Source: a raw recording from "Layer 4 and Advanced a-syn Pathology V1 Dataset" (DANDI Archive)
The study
Mice received alpha-synuclein preformed fibrils, which seed Lewy-like aggregates, in primary visual cortex (V1). Neuronal calcium was then imaged there in vivo, in layer 4 at 3-6 months after injection and, in another mouse line, at an advanced stage of pathology.

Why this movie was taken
It is one of many runs collected to follow V1 activity, and was not chosen for what it shows. It is a spontaneous activity run in live Scnn1a-Cre:GCaMP8s mouse 1778, 4 months after injection; the file does not say whether this mouse got fibrils or was a control. GCaMP8s, mainly in layer 4 excitatory neurons, brightens when they fire; it does not label aggregates. Left: two-photon fluorescence, fixed contrast. Right: same field, dF/F above each pixel's 30th percentile in this clip, 0% (black) to +94% (white); fine speckle is noise and embossed edges are tissue motion. Imaging was at 10 Hz; four raw frames are averaged per frame (0.4 s), so faster events are blurred. The clip is 59.6 s, raw frames 921-1520 of 3000, rigidly aligned and smoothed. No bleaching correction is stated. Spatial scale and depth are not given for this file; orientation may be rotated or mirrored.

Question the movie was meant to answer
What spontaneous calcium activity, if any, do labelled V1 neurons show at this time after injection?

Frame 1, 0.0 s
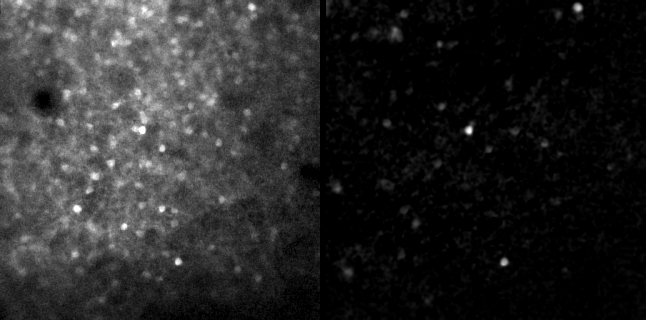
The labelled V1 network is in a sparse state, with a few neurons carrying raised calcium while most of their neighbours sit near baseline. These are mainly layer 4 excitatory cells, which receive visual input from the thalamus, excite one another locally, are held in check by inhibitory interneurons, and pass signals on to layer 2/3. Spikes open voltage-gated calcium channels, and GCaMP8s brightens as it binds the calcium; its slow decay means that a bright soma may have fired a moment before.

The strongest signal comes from one soma near the middle of the field, with two others clearly active, far from it and from each other, and several weakly raised. Other cells are bright in raw fluorescence but nearly silent in dF/F, so their brightness probably reflects high indicator expression or steadily raised calcium rather than a fresh burst. The diffuse glow between somata is probably labelled neurites plus out-of-focus cells, and the round dark gap is probably a blood vessel.

The run asks how this network fires without a set stimulus. Seeded alpha-synuclein could alter synapses and excitability, but aggregates are unlabelled and this mouse's treatment is unknown, so no pattern here can be assigned to pathology.

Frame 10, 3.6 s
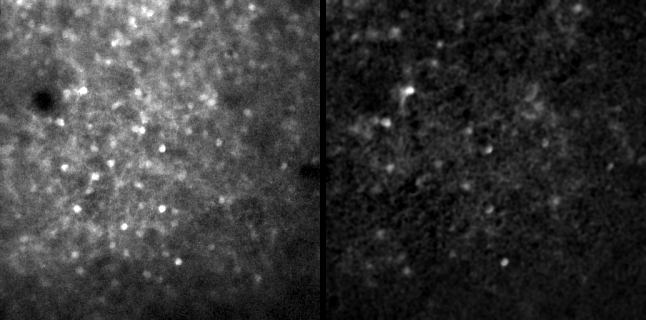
Activity is passing from one small set of neurons to another rather than spreading through the network. The central soma stays bright for about 1.6 s, then falls to roughly half its signal by 3.2 s. GCaMP8s usually fades within a second or so after a brief burst, so this cell probably kept spiking through the plateau, and its drop marks the slowing of firing as pumps and exchangers clear calcium. The two distant active somata first gain calcium, peaking around 1.2–1.6 s as a right-edge cell and one right of centre also switch on, and then all four decline. Neither distant cell has gone silent by 3.6 s. The near-coincident rise of separate cells fits a brief shared input, although chance overlap is possible.

Meanwhile a soma beside the presumed vessel switches on by 2.8–3.2 s and is strong at 3.6 s, with a short tail that may be calcium in a proximal dendrite. A nearby cell, already raised at 1.2–1.6 s, brightens again; shared input or local excitation could link them, but two cells cannot show that. The diffuse signal also rises across the field, perhaps from neurite activity; lateral tissue movement can emboss edges but would not lift the whole field.

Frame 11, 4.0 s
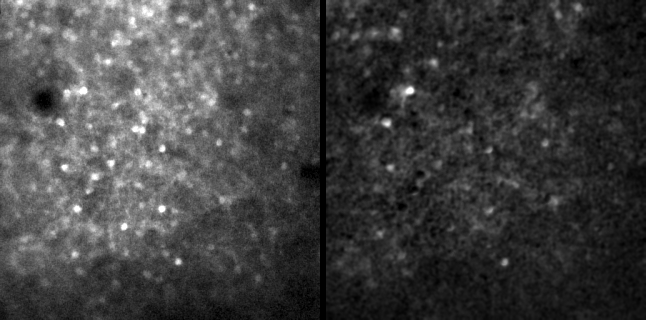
The two neurons near the presumed vessel hold or gain calcium while the diffuse signal climbs across the whole field and most other somata stay level or fade. The soma beside the vessel remains near the display ceiling, which fits continued spiking or simply GCaMP8s that has not yet released its calcium. Its neighbour strengthens a little further, as does a soma above the pair. The tail on the vessel-side soma is still visible but less distinct against the rising glow, so it does not show whether a thin process is clearing calcium faster than the cell body.

The lower distant soma weakens further, as does the central one, now only a crescent that owes something to a small sideways shift.

The diffuse rise is substantial: average fluorescence over the field is about a fifth higher than at 2.4 s, while the pattern of resting somata is as well preserved as in quieter moments. A sideways shift could not raise the average, and a focus change should alter that pattern. Calcium in neurites and out-of-focus labelled cells is therefore the likelier source, although a brief change in illumination cannot be excluded. In layer 2/3 of mouse V1, neuropil fluctuations are coherent over at least 200 µm [PMC5519560], so a field-wide rise need not mean that most somata fired.

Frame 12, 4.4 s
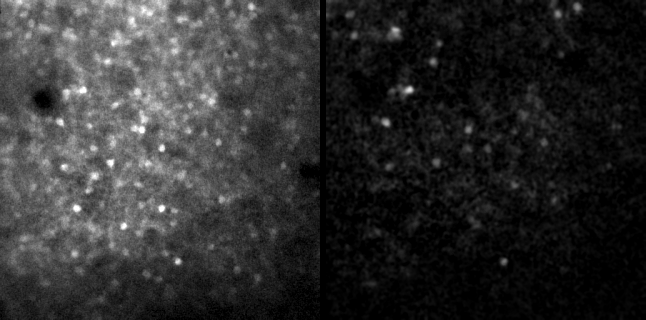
The diffuse signal drains within 0.4 s and uncovers the few somata that still hold calcium. Nearly every cell dims at this step; several cells between the vessel pair and the middle of the field, and two at the far edge, stand out mainly because the glow around them has gone. They were already modestly raised, so no new burst is needed to explain them. Their scatter fits loosely shared input as well as independent firing.

The two neurons near the presumed vessel stay raised but dim, as expected if firing slows while GCaMP8s releases its calcium. The central soma is weak but round, suggesting that some residual calcium is real.

The elongated streak and the tail vanish with the haze while the vessel-side soma remains strong. A thin dendrite clearing faster than its soma would look like this, but so would a process outside the focal plane, so the tail stays unassigned. The pattern of resting somata is preserved through the haze and its fall, which argues against a gross focus shift. A fast fall suits the end of a short neurite response, because GCaMP8s can decay over a few hundred milliseconds, though an illumination change remains possible.

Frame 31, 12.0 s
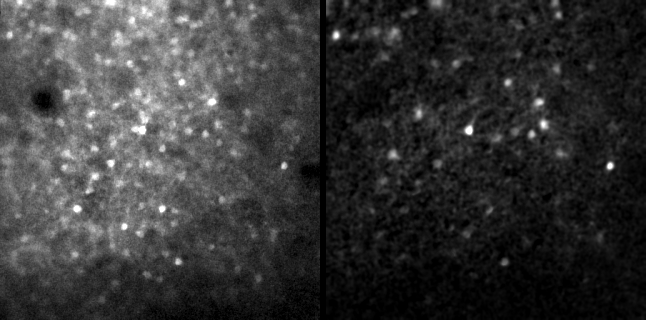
The network passes through a lull led by one neuron, then a wider set becomes active. The pair near the presumed vessel fades by 5.6 s, as expected once firing stops and calcium is cleared. The central soma behaves differently: only moderately raised at 4.4 s, it jumps back to high calcium at 4.8 s, sags to about half by 6.4 s and climbs again by 7.6–8.0 s. It is the same cell that led at 0.0 s. Repeated returns like these need new spikes, so it is probably firing in separate bursts rather than clearing one load slowly, and from 10 s it stays close to the display ceiling.

By 8.8–9.6 s, several somata to its right and two near opposite edges have switched on. One of the right-hand group peaks then and dims, while neighbours join by 10.8 s. One edge cell fades and rebrightens by 12.0 s, suggesting two bursts. This staggered recruitment fits a slow rise in shared drive, such as arousal or thalamic input, perhaps with local excitation, but chance overlap is possible.

The diffuse signal also rises in steps at 10.0 and 11.6–12.0 s, perhaps from neurites, as more somata are active. The central soma shows a faint tail at 12.0 s that could be dendrite or underlying tissue.

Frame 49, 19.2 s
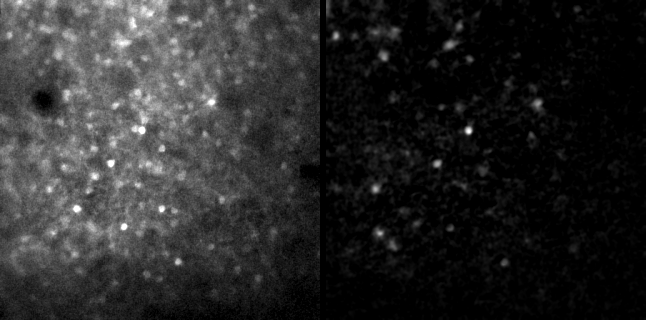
Activity moves from the right-hand group to another scattered set while one neuron stays active throughout. The bright edge cell on the right loses most of its signal by 13.2 s and most of the right-hand group dims by 14.4 s, as expected when bursts end and calcium is cleared; one of that group fires again around 16.0 s. The mid-field soma, the central cell of the opening, stays at the display ceiling to about 17 s, dips at 18.4 s and has partly recovered by 19.2 s. A rise after a dip needs new calcium entry, so it probably keeps spiking.

By 15.2–15.6 s a second soma below and to its left, another further left and a pair beyond that have all brightened. The second soma holds a plateau from 16.0 to 18.4 s, then dims as its left-hand neighbours persist. Their similar onset suggests shared input, but different decays suggest that each cell's firing ends separately. The left edge cell rebrightens at 18.0 s, so some neurons rejoin, and two upper cells gain calcium by 18.8 s.

The diffuse signal rises and falls without matching these individual somata. The mid-field soma's tail fades with the glow by about 13 s while its cell body stays at the ceiling, so dendritic calcium and a displaced process cannot be told apart.

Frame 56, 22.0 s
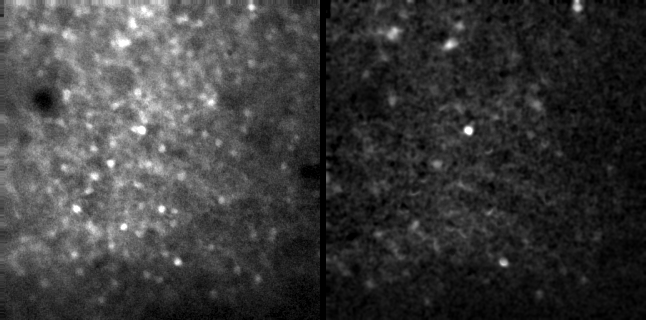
The active set turns over again, with one group of neurons falling silent as several earlier ones return. The second soma, its partner further left, the lower-left pair and a cell near the upper left all dim between 19.2 and 20.8 s and are weaker or gone by 22.0 s, which fits firing that has ended and calcium being pumped out.

The mid-field soma completes its recovery from the 18.4 s dip, regains the display ceiling by 20.4 s and holds there. A renewed run of spikes explains this better than slow clearance, which cannot raise calcium. The top-edge soma switches on at 20.0 s and stays bright, and the lower soma gains calcium from 19.6 s. These two are the distant cells that were active with the mid-field soma in the opening seconds, so the same three neurons are strong together again after about 20 s. Recurrent shared input could favour such a set, but one repeat may be chance. Two other cells near the upper edge strengthen from 20.8 s.

The diffuse signal climbs from 20.8 s. Crescents and torn margins at 22.0 s show that tissue movement accompanies it, but sideways movement alone would not raise the field's average; neurite activity probably contributes.

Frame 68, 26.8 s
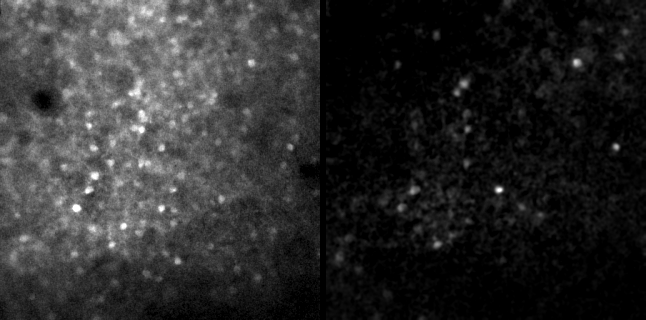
The network hands activity to a new set of neurons in a near-synchronous step, the most complete turnover so far: the cells that become strong here were all quiet earlier in the clip. By 23.2–23.6 s, one soma directly below the mid-field cell and one above it switch on, while a lower cell, already raised at 22.8 s, becomes bright. The cell below dims by 25.2 s and the lower cell by 26.0 s, as firing stops or slows and calcium is cleared.

A soma to the lower right joins at 24.4 s and stays bright to 26.8 s, probably by repeated spiking. The cell above fades after 25.2 s as its immediate neighbour rises, so adjacent neurons need not fire together. An upper-right soma builds gradually, and a right-side cell fades and then rebrightens.

Meanwhile the upper-edge and lower cells of the previous set fade, and the mid-field soma declines from about 24.0 s. A change in shared drive, or in the balance of inhibition, could replace one set with another. The resting pattern also shifts slightly from about 22 s, so a small tissue or focal displacement may have helped. Resting outlines of new cells were visible before it, and those of several old cells remain afterwards, so loss of the cells from view is not enough to explain the switch.

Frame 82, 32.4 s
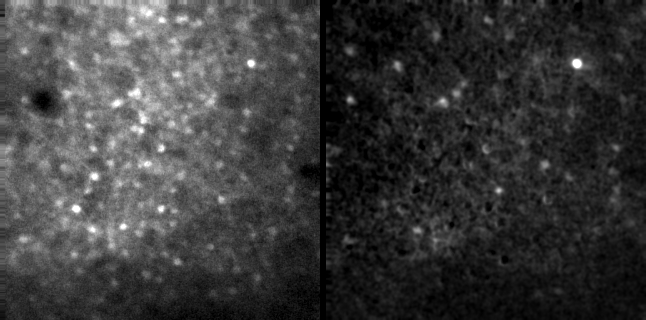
The network passes through a deep lull, then one neuron dominates while a few others rejoin. By 28.8 s most somata are near baseline: the lower-right cell, bright to 27.6 s, has largely faded, as expected when spiking stops and calcium is cleared. The diffuse signal falls too while the pattern of resting somata is unchanged, so a withdrawal of shared drive from neurites fits better than a loss of focus.

The upper-right soma stays raised through the lull and then climbs from about 29.2 s, holding at the display ceiling from 30.0 s. Repeated spiking probably sustains it, since one burst would have decayed; its true peak cannot be read. A soma on the far side of the presumed vessel switches on by 29.6 s, together with a low soma that flares for little more than a second. By 31.6 s the adjacent pair above mid-field returns with a third neighbour, which strengthens by 32.4 s; common input or local excitation could explain this. The lower-right cell and the right-side cell also refire from 31.2 s. The mid-field soma and the other cells that led before about 22 s do not return.

The diffuse rise at 32.4 s accompanies crescents, dark pits and a jagged edge, so movement distorts the picture then, and it cannot be read as network-wide firing.

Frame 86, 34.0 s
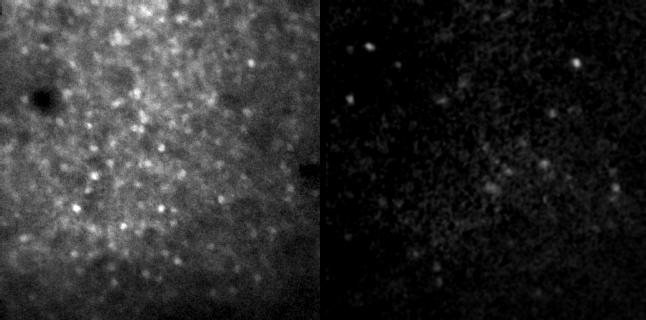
The network empties out around a brief jolt of the tissue, leaving a few neurons with raised calcium. The upper-right soma stays at the display ceiling through 32.8 s and is visibly dimmer by 34.0 s, so its long run of spikes has probably slowed or stopped while calcium is cleared. The trio above mid-field fades unevenly: two cells weaken first and the third follows, again suggesting separate endings to firing.

A soma near the upper left, above the presumed vessel, switches on by 33.2 s and stays bright as the tissue settles, which favours real spiking over displacement. The cell beyond the vessel remains raised, and one near the right edge strengthens by 34.0 s.

Every soma smears along the same diagonal at 33.2 s, probably from an animal movement. The diffuse signal peaks just before, at 32.8 s, with few embossed edges, so a neurite response linked to arousal is possible. Its collapse by 34.0 s could reflect lost drive or altered focus.

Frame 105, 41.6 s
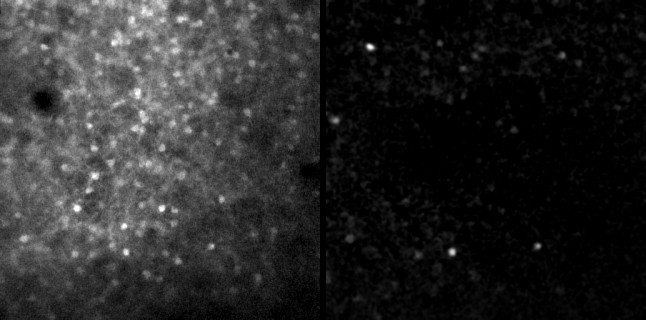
The network falls into its deepest lull so far, then restarts with only a few neurons. The right-edge cell jumps at 34.4 s, and a soma beside the trio above mid-field flares at 35.2 s. By 36.4 s both have nearly faded, which fits short bursts followed by calcium clearance. The upper-right soma was still active to 35.6 s, so its firing lasted longer than I suggested at 34.0 s.

At 36.4–37.6 s almost the whole field is near or below baseline, as if shared drive had been withdrawn from both somata and neurites. The pattern of resting somata matches the active seconds that follow almost as well as successive stretches match each other, so a focus change is unlikely; an illumination change cannot be fully excluded.

The upper-left soma dims only partly in this trough and recovers by 38.4–39.2 s; a signal lasting over 8 s implies repeated spiking. A low soma, the one that flared near 30 s, switches on at 38.0–38.4 s as the diffuse signal returns, and persists. A soma far to its right becomes visible at 40.0–40.4 s and strengthens by 41.6 s. A left-edge cell, raised since about 35.6 s, strengthens too, so recruitment is again staggered.

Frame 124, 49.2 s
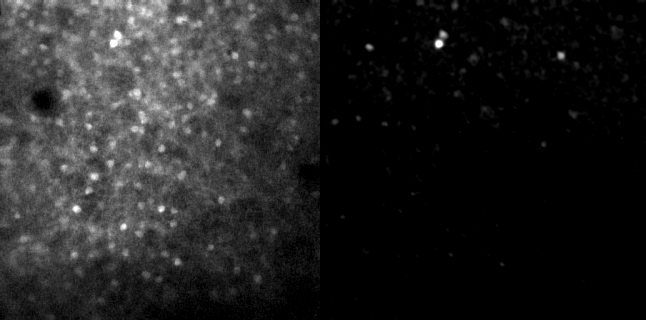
The active set is handed over again, with two neurons holding on until the diffuse signal collapses. The upper-left and left-edge somata stay bright to 48.0 s. For the upper-left cell this extends a run begun at 33.2 s, so repeated spiking is likely, though slow calcium clearance or a raised resting level is possible. The low soma and its distant companion have largely faded by 44.0 s, as a mid-right cell peaks and then dims by 45.6 s, consistent with a burst of a few seconds.

An upper-central soma has been gaining calcium since about 40 s. It steepens after 44.4 s, reaches the display ceiling by 45.6 s and holds, and its adjoining cell joins at 48.4–48.8 s. Progressive recruitment followed by sustained spiking fits; local excitation or shared input could link the two.

The diffuse signal builds to 47.2–48.0 s, when several scattered somata brighten briefly, including one in the trio above mid-field at 48.4 s. It collapses by 49.2 s as both long-active cells dim. The pattern of resting somata is preserved, so withdrawal of drive to neurites fits better than a focus shift. The upper-central pair stays strong and an upper-right soma brightens, so not all firing stopped.

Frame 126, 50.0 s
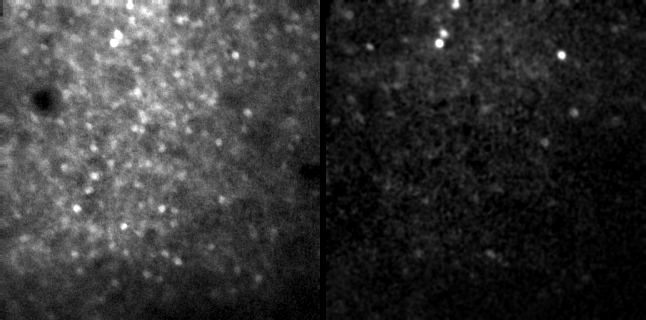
A small group of neurons near the upper edge takes over the activity as the previous long-running cells weaken. The upper-right soma, which had sagged slightly at 49.2 s, reaches the display ceiling by 49.6–50.0 s and holds, as expected when a burst opens calcium channels faster than pumps can clear the calcium. The upper-central soma stays bright and its adjoining cell strengthens, so both probably keep spiking. A top-edge soma, faint at 49.2 s, is strong by 49.6 s, although tissue shifting into view could add to its rise. Two right-side cells gain calcium modestly. Shared input could link these cells, but their levels differ.

The diffuse signal returns, first in the upper half, where these somata lie, and then more widely. Streaky texture at 49.6 s shows slight movement, but the pattern of resting somata matches the trough and the recovery, so refocusing does not explain the return. Renewed calcium in neurites is the likelier reading, although a change in illumination is not ruled out by this alone. The upper-left soma lifts only briefly with the returning glow and is weaker again at 50.0 s, which favours a real decline in its long run of firing.

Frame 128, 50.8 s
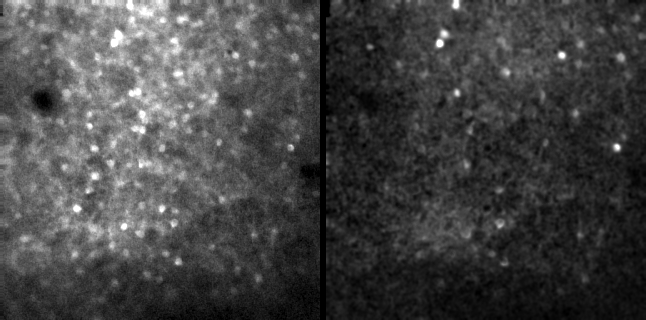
The network now recruits more widely, with new neurons joining while the earlier upper-edge group mostly holds. The right-side cell and the soma of the trio below the upper-central pair, both seen in the 23–27 s set, appear at 50.4 s and strengthen by 50.8 s. This stepwise rise in compact somata fits spikes admitting calcium over several hundred milliseconds. Other upper and right-hand cells and one low soma join by 50.8 s, so that about nine of the detected somata gain more than 20 percentage points over their surroundings within 0.8 s. That is about the most expected if cells fired independently. Near-coincident onsets in cells so far apart favour shared thalamic or arousal-related drive over local excitation alone, though chance overlap remains possible.

The upper-central pair stays bright, whereas the upper-right soma dims slightly, so its burst may be easing. The two right-side cells noted at 50.0 s barely change, so they do not follow the general rise.

The diffuse signal reaches its highest level so far, including a patch around the low soma, so active neurites probably contribute. Crescent-shaped somata show some movement, but the resting pattern is well preserved, so a focus change is unlikely to account for most of the recruitment.

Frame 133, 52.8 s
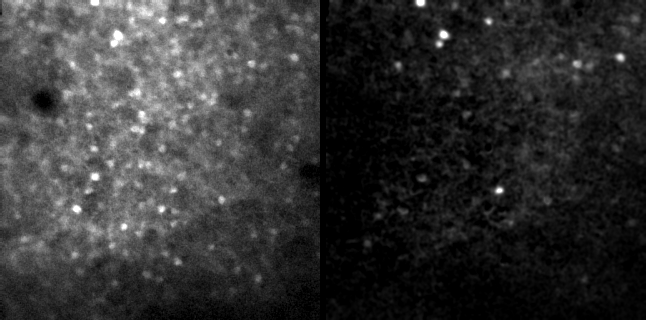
The broad recruitment breaks up, and firing passes to a few neurons with separate time courses. The near-right-edge soma and the upper-right soma drop from 51.2 s and are weak by 52.8 s, as expected when short bursts end and calcium is cleared. The trio cell below the upper-central pair fades too.

Meanwhile the lower-right soma that ran at 24–28 s and refired near 32 s, faint at 50.8 s, is bright by 51.2 s and stays so, probably through repeated spikes. A cell at the far upper right strengthens to 52.4 s. Beside the fading upper-right soma, the neuron that ran from about 30 to 35 s regains calcium at 52.4 s. A top-edge soma jumps to the display ceiling at 52.0 s as its neighbour there dims, although tissue entering the field could contribute. Within the upper-central pair, both at the ceiling through 52.4 s, the lower one weakens by 52.8 s while the upper holds, so any shared input does not set both firing rates.

The diffuse signal falls, recovers at 52.4 s and falls again without most of these somata following. The low crescent-shaped cell faded at once, but other cells recruited by 50.8 s decay over a second or more or strengthen further, so most of that recruitment was probably calcium rather than displacement.

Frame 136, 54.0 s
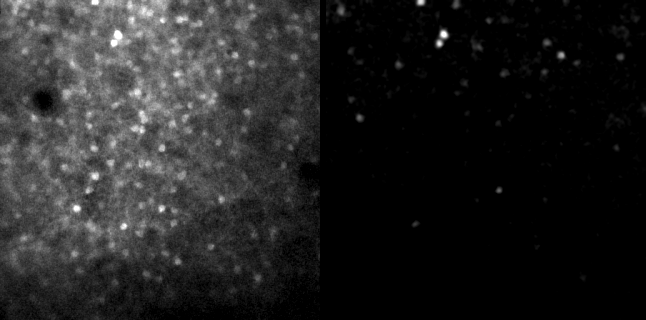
Firing moves to another small set of neurons, then the diffuse signal collapses while several somata keep their calcium. The lower-right soma and the far upper-right cell dim from 53.2 s, before the collapse, so their firing has probably slowed or stopped while calcium is pumped out.

By 53.6 s, the upper-right soma that had burst at 49–51 s refires, a neighbour above it switches on, and one beside the presumed vessel does too; all remain visible at 54.0 s. Shared input could recruit both sites, with local excitation perhaps linking the neighbours, although chance overlap is possible. In the upper-central pair, the lower cell dips to 53.2 s and then recovers as its partner stays at the display ceiling, suggesting renewed spiking.

Between 53.6 and 54.0 s the diffuse signal falls almost to baseline across the field. The resting somata keep their pattern, so reduced neurite activity fits better than a focus change, and a fall within 0.4 s is compatible with the fast decay of GCaMP8s. An illumination change is not excluded. Lost surrounding glow probably exaggerates the dimming of weaker somata. The bright pair and top-edge cell show that calcium remained high in a few cells.

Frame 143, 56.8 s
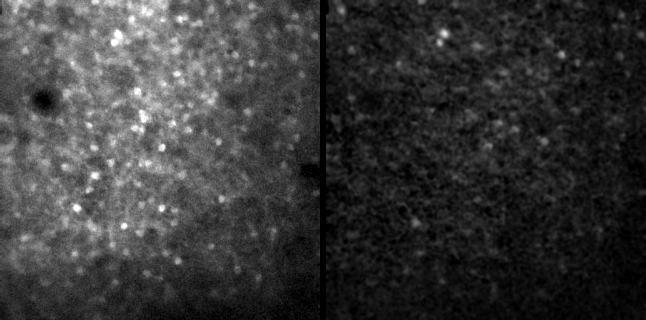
The network sinks into its deepest lull so far, then the diffuse signal returns faster than any strong somatic activity. The upper-right pair and the cell beside the presumed vessel weaken sharply by 54.4 s, as expected when short bursts end and calcium is pumped out. Average fluorescence is lowest at 54.8–55.2 s, when little remains except the upper-central pair, which fades over about 2 s, the lower cell further than the upper. That is slow for GCaMP8s after one brief burst, so spiking probably tapered off, although residual calcium could contribute; their brightness at 54.0 s was therefore weaker evidence of ongoing firing than I implied.

From 56.4 s, and strongly by 56.8 s, the diffuse signal rises across nearly the whole field, lifting its average by about a third above the trough. About ten scattered somata gain modestly, including several right of centre. Returning thalamic or arousal-related drive could activate neurites before most somata fire strongly. The resting somata stay in register and keep the same pattern in the trough and the rise, which argues against a focus shift; a change in illumination is harder to exclude. The upper-central pair's rebound may be partly this added glow.

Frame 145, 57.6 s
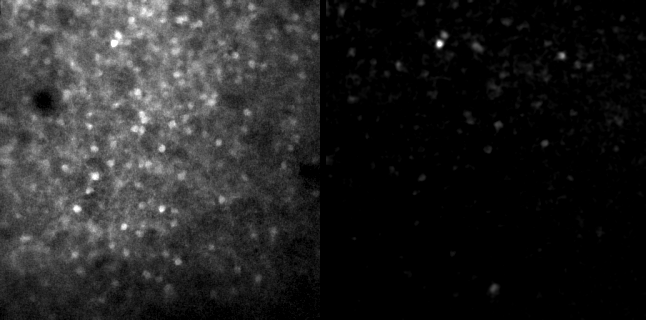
Firing swaps between the two neighbours of the upper-central pair as the diffuse signal falls away. The lower cell, the weaker of the two at 56.8 s, becomes by far the brightest soma at 57.2 s and holds, while its partner dims. A fresh burst in the lower cell fits best, because its calcium rises against the falling glow; the upper cell has probably stopped or slowed its spiking. Any input they share therefore does not fix when each fires, although both were active together for several seconds earlier.

A soma to the pair's right strengthens slightly, and one near the lower edge appears at 57.2 s and persists, so a few separate neurons are recruited. The right-of-centre somata never become strong.

The diffuse signal drains within 0.8 s, over the whole field and slightly more completely from the lower part. Its rise was brief and drew in few strongly active somata, so if it was returning drive it did not last. The resting pattern is the same before, during and after, which makes a focus shift or tilt unlikely. A short neurite response that mostly failed to fire the labelled somata fits, with an illumination change the main remaining alternative.

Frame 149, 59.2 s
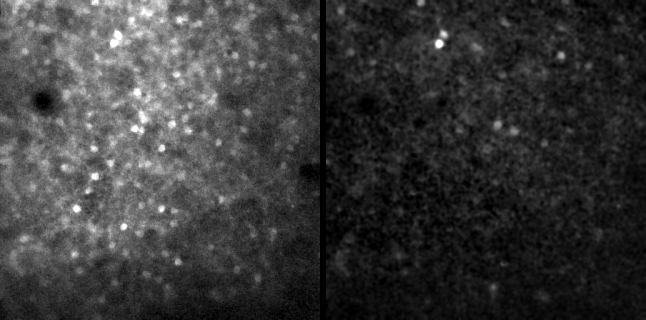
The network drops into another short trough, then calcium returns as a few neurons stay active. At 58.0 s nearly everything falls to baseline except the lower cell of the upper-central pair, which dims modestly and is back at the display ceiling by 58.4 s. Raised since 57.2 s, it is probably firing repeatedly. Its partner stays weaker until 58.8 s and brightens clearly at 59.2 s, so its spiking has probably resumed, although added glow contributes.

A soma right of centre strengthens from 58.4 s, and an adjacent cell switches on at 59.2 s; shared input or local excitation could link them. The adjacent cell is the mid-right neuron that peaked near 44 s, so it has been silent for over ten seconds and is now rejoining. The low soma and one on the right weaken into the trough and regain only what the background adds, which fits ended firing and calcium clearance.

The diffuse signal builds over about 1.2 s with the resting pattern intact and few embossed edges. This fits a neurite response to returning drive, and makes a focus change less likely, but the recording cannot separate neurites from out-of-focus cells or an illumination change.

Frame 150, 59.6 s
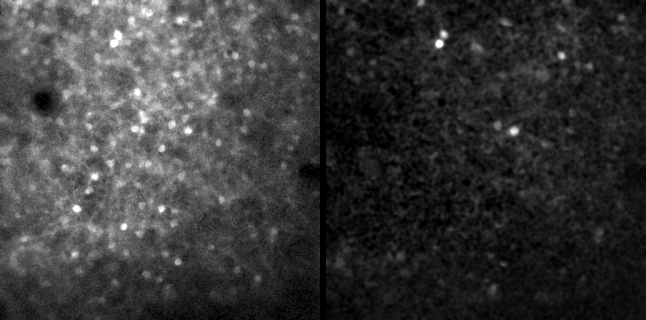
Firing favours a different one of two adjacent neurons right of centre while the upper-central pair stays active. The cell that switched on at 59.2 s brightens sharply within 0.4 s, and the rise is also plain in raw fluorescence, so further spikes are probably admitting calcium faster than it is cleared. Its neighbour, which had been strengthening since 58.4 s, stops rising and dims, as expected if its firing slowed. Any input they share therefore does not set their firing together. In the upper-central pair, by contrast, both cells are now high: the lower stays at the display ceiling and the upper holds its recovery, which supports renewed spiking in both.

The diffuse signal stops building and thins slightly while these somata stay bright, so general background gain does not explain them.

Over the minute, the labelled neurons show sparse activity with continual turnover, a few long runs and repeated lulls. The most complete change came at about 22–26 s, when the early active set gave way to a different one that supplied the rest of the clip. Without treatment identity or a comparison, none of this can be assigned to alpha-synuclein pathology.

